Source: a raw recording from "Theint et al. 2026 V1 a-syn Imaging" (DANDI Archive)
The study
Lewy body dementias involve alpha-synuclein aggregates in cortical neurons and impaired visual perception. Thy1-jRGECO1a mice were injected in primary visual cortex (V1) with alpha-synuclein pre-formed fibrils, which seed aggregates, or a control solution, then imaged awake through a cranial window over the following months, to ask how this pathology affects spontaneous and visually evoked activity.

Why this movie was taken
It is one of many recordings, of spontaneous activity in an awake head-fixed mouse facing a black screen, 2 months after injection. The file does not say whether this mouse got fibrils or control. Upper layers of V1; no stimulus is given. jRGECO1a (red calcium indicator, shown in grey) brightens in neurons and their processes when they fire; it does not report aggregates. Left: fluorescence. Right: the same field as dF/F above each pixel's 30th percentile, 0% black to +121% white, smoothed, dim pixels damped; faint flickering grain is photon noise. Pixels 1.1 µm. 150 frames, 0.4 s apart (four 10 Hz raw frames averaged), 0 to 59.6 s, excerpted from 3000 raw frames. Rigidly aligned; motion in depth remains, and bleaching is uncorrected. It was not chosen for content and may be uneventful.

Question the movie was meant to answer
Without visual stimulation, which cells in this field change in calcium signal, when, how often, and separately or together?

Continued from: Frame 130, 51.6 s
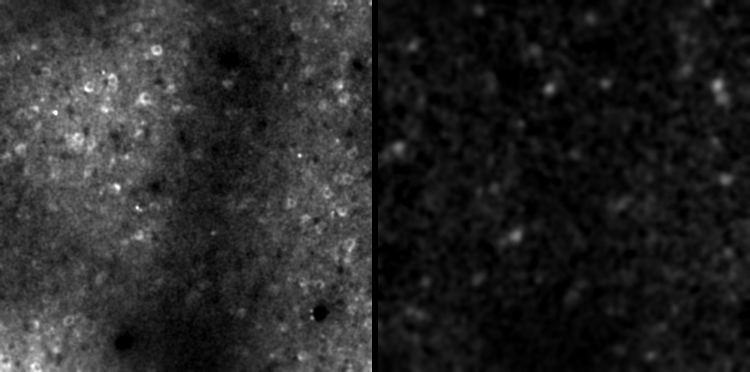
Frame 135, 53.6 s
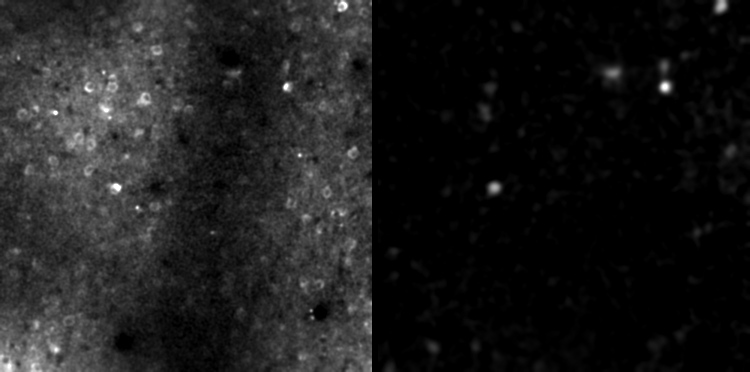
Firing narrows to a few neurons while shared neuropil calcium falls back. The strongest burst is across the dim band: a compact soma barely raised at 52.8 s brightens at 53.2 s and is now close to the top of the dF/F scale, while its surroundings stay dark. This stepwise climb fits spikes adding calcium faster than it is cleared, though the cell's resting brightness also varies with focus. A weaker patch just beyond it rises too, either its dendrite or a second cell.

The corner soma on the same side, which had fired at 18.8–20.4, 27.2 and 39.6 s, flares again now. The compact soma on the brighter side that rose at 47.6 s rises at 52.0 s, partly fades, then climbs again from 52.8 s, so it probably fires twice. A diffuse cell by the vessel in the band brightens alongside, but several rings newly sharpen elsewhere, so refocusing may contribute.

The field-wide neuropil rise at 51.6 s is largely gone by 52.4 s. A brief input would clear as quickly as a depth or light change, so its brevity argues only against sustained arousal. Three cells across the band brighten at 52.0 s and fade quickly; refocusing is likely there too.

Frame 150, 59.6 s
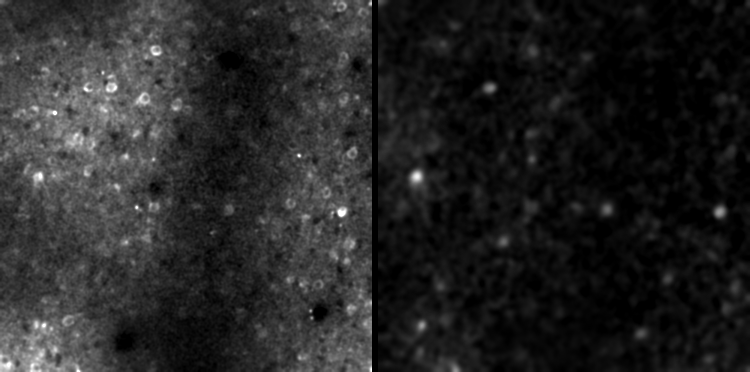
Firing stays sparse and mostly weaker until the end, passing between neurons on both sides of the dim band. Two of the three cells brightest at 53.6 s are still well raised at 54.0 s, and all are low or fading by 54.4 s, a normal rate of calcium clearance. The corner neuron near the lower edge rises again at 55.2–55.6 s, far more weakly than in its earlier bouts. Across the band, an edge ring is raised at 56.8–57.6 s and clear by 58.4 s; it is the ring that fired in the first second. A ring near a probable vessel climbs from 57.2 s, peaks at 58.0 s and fades more slowly. Their persistent outlines support real spiking. A pyramidal neuron among the brighter-side cells rises briefly at 56.8 s.

The strongest rise now is near the side edge. It begins at 59.2 s in a soma that also flared at 17.6 s, and another rises across the band; both were indistinct at 58.4 s, so refocusing may contribute.

Across the minute, spontaneous activity is mostly brief bursts, many from the same neurons firing again, with occasional overlap. Truly shared firing remains hard to separate from brain motion, and none of this identifies fibril or control treatment.

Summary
Upper-layer V1 excitatory neurons, mostly pyramidal given the Thy1 promoter, admit calcium when they spike and then clear it. jRGECO1a reports this as a fast rise and a fast fade: in V1 of anaesthetised Thy1-jRGECO1a mice the signal halves in roughly 0.11–0.18 s [PMC6181368]. Signals that stay high for a second or more here therefore probably mean continued spiking. With only a black screen, firing probably comes from recurrent input and arousal state.

At any one moment activity is sparse, but the same neurons return. A ring close to the dim band fires at about 13.6, 20.4, 23.6, 28.4, 39.2 and 42.0 s. A corner soma across the band has clear bursts at 9.6, 18.8, 27.2, 39.6 and 53.6 s. A corner neuron on the brighter side stays raised from 31.2 to 35.2 s, with peaks at each end, and fires again at 37.6 and 49.6–50.4 s. Two neurons fire in sequence at 12.0 and 12.8 s and repeat it at 16.0 and 16.4 s. Two others reverse their order between 37.6 and 40.4–42.0 s.

Neuropil rises most at 0.0 and 28.8 s (about 14% above baseline), then at 15.2, 16.4, 18.0 and 35.6–36.0 s (about 10%). It is low around 22.8, 33.6 and 47.6 s. At 36.4 and 46.8 s the rings dim with the neuropil, so light loss or depth motion probably adds to those drops.

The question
Partly answered. About 125 soma-sized sites rise clearly at least once, on both sides of the dim band and inside it; some are probably refocused rather than firing. On average under 3% are active at a time. About half rise twice or more. Most transients fall to a quarter of their peak within about 0.8 s. Rings that persist before and after a rise give the best evidence.

Most rises are separate, but up to eleven cells are raised together at 39.6 s, about eight at 35.6, 37.2 and 39.2 s, and seven at 44.8 s. Co-activity over the minute is modestly greater than when each cell's timing is shuffled, which fits some shared drive, but depth motion could produce the same excess. In two recordings of this mouse viewing gratings, the strongest rhythm in the field-wide signal is the 4-s stimulus cycle, absent here, so that signal can carry real shared calcium. One minute is too short for reliable rates. Weak firing, and silence in the dim band, cannot be judged. Fibril effects cannot be inferred.

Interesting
1. A minority of neurons burst again and again, some every 2 to 4 s for part of the minute (12.0, 14.0 and 16.0 s in one; 39.2, 42.4 and 44.8 s in another), while neighbours stay near baseline. This could reflect higher excitability or stronger recurrent drive. I am confident in the repeats, but not in the cause. The full 3000 frames, then targeted patch recording, could test it.

2. Somata are stretched at 34.4 s as neuropil rises, and again at 50.8 s, just before the 51.2–51.6 s rise. Arousal is known to modulate mouse V1, though studies disagree on direction [PMC5883328]; depth motion could imitate it. The largest rises, at 0.0 and 28.8 s, come without obvious stretching, so confidence is low. Simultaneous running and pupil recording, with a calcium-insensitive second fluorophore, would separate these.

3. Several compact, intense spots persist from 0.0 to 59.6 s with little dF/F rise while somata come and go. They may be lysosomal indicator, as shown for jRGECO1a with LAMP-1 staining [PMC4846379] and reported in Thy1 lines [PMC6181368], although other autofluorescence is possible. The brightest are clipped in this display, so their steadiness is partly untested. LAMP1 staining in this tissue and imaging at another wavelength could tell.

